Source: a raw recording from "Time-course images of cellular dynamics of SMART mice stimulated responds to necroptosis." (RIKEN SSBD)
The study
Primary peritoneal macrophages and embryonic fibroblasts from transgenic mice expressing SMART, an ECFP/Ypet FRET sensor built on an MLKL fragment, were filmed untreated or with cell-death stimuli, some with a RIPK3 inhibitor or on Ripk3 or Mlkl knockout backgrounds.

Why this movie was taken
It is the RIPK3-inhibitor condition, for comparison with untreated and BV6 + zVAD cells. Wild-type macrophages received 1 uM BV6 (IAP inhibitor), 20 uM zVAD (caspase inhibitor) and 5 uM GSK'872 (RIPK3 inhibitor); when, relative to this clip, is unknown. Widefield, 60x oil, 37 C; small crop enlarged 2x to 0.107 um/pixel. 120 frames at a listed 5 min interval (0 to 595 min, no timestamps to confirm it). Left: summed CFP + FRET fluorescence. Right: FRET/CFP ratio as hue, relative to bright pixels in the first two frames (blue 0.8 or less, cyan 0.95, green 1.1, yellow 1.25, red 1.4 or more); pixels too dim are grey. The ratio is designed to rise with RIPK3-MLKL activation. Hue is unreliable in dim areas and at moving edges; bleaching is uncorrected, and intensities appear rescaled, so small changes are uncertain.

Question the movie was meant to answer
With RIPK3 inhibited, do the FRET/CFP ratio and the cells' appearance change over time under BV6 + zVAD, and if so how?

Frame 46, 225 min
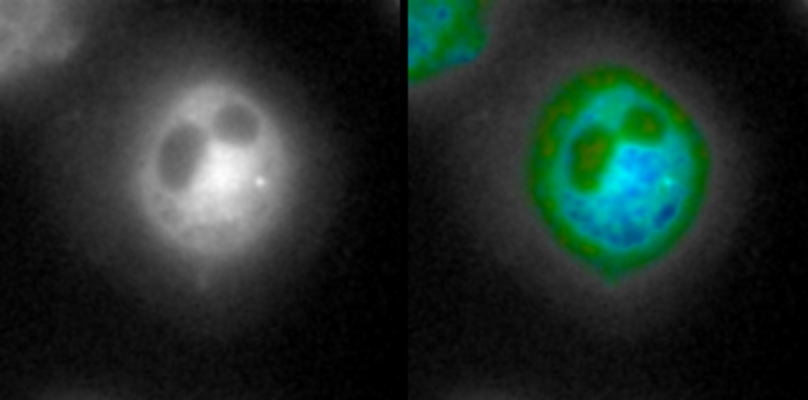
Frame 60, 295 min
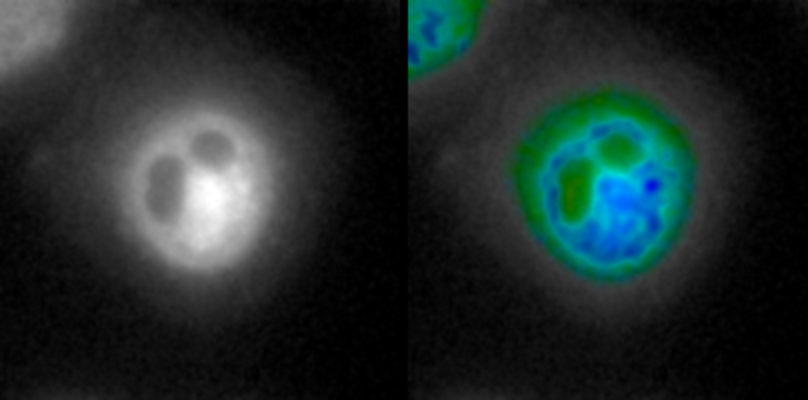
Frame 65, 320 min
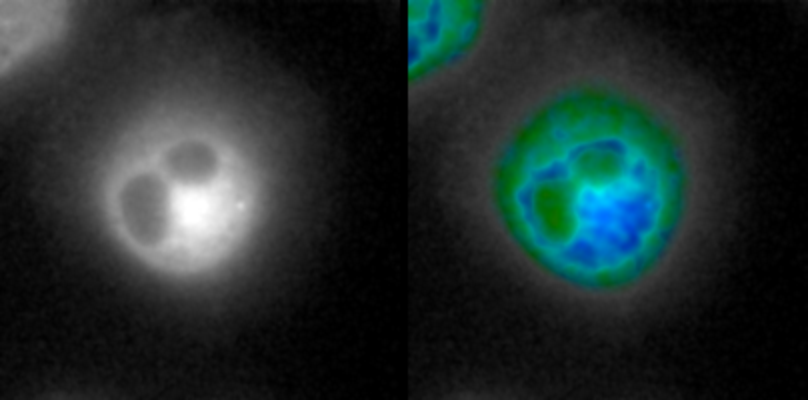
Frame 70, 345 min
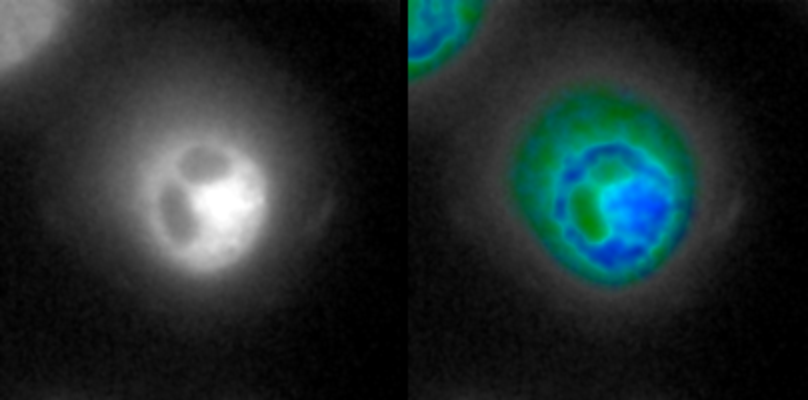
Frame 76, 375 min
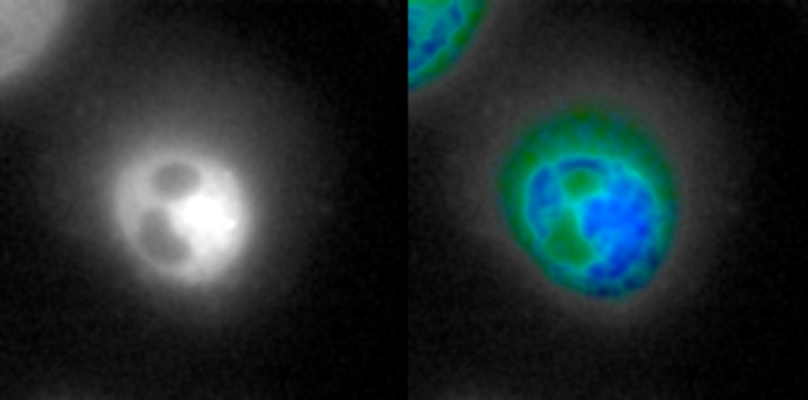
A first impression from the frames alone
Nuclear pair and perinuclear mass make one persistent turn of roughly three quarters of a circle, after hours with little rotation. Seen in frames: the line from the larger to the smaller compartment swings back by only about 20 degrees over 0-200 min. It then turns steadily the other way (counterclockwise as displayed), adding by eye about 260-290 degrees by 595 min. No sampled frame shows a clear reversal. The turn is slow until about 320 min, moderate to 405 min, slow again to 475 min and fastest at about 475-535 min. The brightest cytoplasm turns the same way by a similar amount, keeping its place beside the pair, while the outline lengthens, shortens and moves back and forth. The notes reported this as separate small turns and did not recognise one directional rotation. Established knowledge: nuclei can rotate in cultured cells through dynein pulling on microtubules or through actomyosin flow, usually as single nuclei. Inference: the two compartments and the bright mass, perhaps the centrosome/Golgi region, may be mechanically linked and driven by a persistent torque that begins as the body compacts. Rotation of the whole cell body over its skirt is the main alternative. Effects of BV6 (IAP loss may affect Rho GTPases and motility) or of RIPK3 inhibition are possible but untested here.

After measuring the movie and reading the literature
Macrophage interior turns most of a circle
Inside one drug-treated mouse macrophage (1 of 1 tracked in this movie), two dark bodies, probably nuclei or nuclear lobes, and the bright cytoplasm beside them turned about 300 degrees in one direction over six hours; a nucleus in an untreated movie also turned about 80 degrees in under an hour, so turning as such needs no drug.

What decides the mechanism could not be tested: there are no DNA, centrosome, microtubule or adhesion labels, no inhibitor of the cytoskeleton, and no other movie long enough. The turn itself is one cell in one movie.

Within that limit the reader's observation holds. I tracked the two sensor-poor compartments of the central macrophage in every frame. For 43 frames the line joining them drifts back by 27 degrees. From frame 44 to 120 it turns counterclockwise by 299 degrees. The larger compartment's own axis turns 323 degrees and the bright cytoplasm 293; texture registered every 20 minutes adds up to 286. The last two share a centre or content with the pair, so they are supporting rather than independent. Small backward steps occur, up to about twice the early noise; no 60-minute window after frame 46 runs backward. An identity swap is excluded by steady size order and steps of at most 20 degrees. The pace is uneven, with a plateau at frames 88-96.

The bright mass keeps its angle to the pair within about 9 degrees, so they turn together. Whether the inner cell body as a whole turns is unresolved. By eye a corner of the dim margin stays in place, but registration of that margin failed, and the outline axis does not follow the turn (net -18 degrees), though it is often too round to say. Most of the compaction precedes the turn. Changing compartment sizes suggest some tilt out of plane; widefield projection may distort the total, but not produce the smooth one-way turn. The crop hides the wider field, and excerpts limit the comparison.

Other movies make turning less special. Of four nuclei with usable tracks, two turned 70 degrees or more: one untreated, about 80 degrees in 40-50 minutes while moving with its cell, and one with GSK'872, 71 degrees the other way in 95 minutes. Two barely turned (+17 and -16 degrees). Four further tracks failed, including both knockout nuclei. So turning needs no drug and has no fixed handedness in these few nuclei; whether a 300-degree run is unusual is unknown.

The source paper, the nearest I opened (PMC9722793), uses this condition to show that FRET does not rise; the passages I read do not discuss rotation. Rotation of nuclei by dynein or actomyosin is established knowledge from other cells; I could not open those papers, and searches returned no macrophage case. I score it as a well-measured single example of a known kind. Linkage, compaction trigger and drug effect remain possibilities only.

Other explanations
1. Turning of the inner cell body over a spread margin that stays put (about 40%). For: pair, bright mass and local texture turn alike; by eye a lower corner of the margin is in about the same place in many frames 50-107. Against: outline axis net -18 deg, and margin registration was unreliable (best shifts 0, 95 and about 180 deg). 2. Nucleus-centrosome rotation inside a stationary cell body (about 35%). For: the outline axis does not follow. Against or missing: no centrosome or microtubule marker, and the outline is often too round to give an axis. 3. Whole cell with its attachments spinning (about 10%): opposed only by the by-eye corner. 4. Tracking, identity swap, camera rotation or focus artefact (under 3%): own-axis measure agrees, steps are small, and by eye the neighbour keeps to its corner. 5. BV6/zVAD/GSK effect as the cause (under 10%): turning also occurs untreated, and drug addition time is unknown; an effect on its length cannot be excluded. 6. Tumbling out of plane: the larger compartment varies between about 9 and 24 um2 after frame 44 in sampled frames, so some tilt is likely; widefield projection can distort the angles and total, but would not by itself give a smooth 300 deg in-plane turn.

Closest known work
Nearest paper opened: PMC9722793, the source; same cells and treatment, reports FRET and death only, so what is left as new is the measured turn in one cell. PMC12863296 (opened for 'rotat', no match): nuclear-envelope microtubule organisation in osteoclasts, relevant to a mechanism but not rotation. PMC7554939 (opening of abstract only): osteoclast/macrophage multinucleation. From memory and not opened: Levy and Holzbaur 2008 (dynein drives nuclear rotation in motile fibroblasts) and Kumar et al. 2014 (actomyosin contractility rotates the nucleus); the ids I guessed were not in the open collection. These are leads for the known kind: nuclei turning in adherent cells. This case would differ in cell type, two compartments and length of the run. No opened paper documents nuclear rotation, so the placing as a known kind rests on established knowledge and the untreated movie.

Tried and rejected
An orbit of the inner body opposite to its spin: -328 deg for the inner-body centre, -285 deg for the bright mass, but 0 net for the pair midpoint, so it depends on the chosen centre and is not claimed. Margin rotation by contour registration: the first version merged the neighbour, the second gave ambiguous shifts. Both Ripk3-KO tracks, the untreated Fig1e binucleate cell and the Fig3b GSK bright cell: overlays drift off target, discarded whatever angle they gave. First segmentation run returned nothing and was redone at half resolution. All ten searches used; several returned physics or unrelated hits, so absence from print is weakly tested.

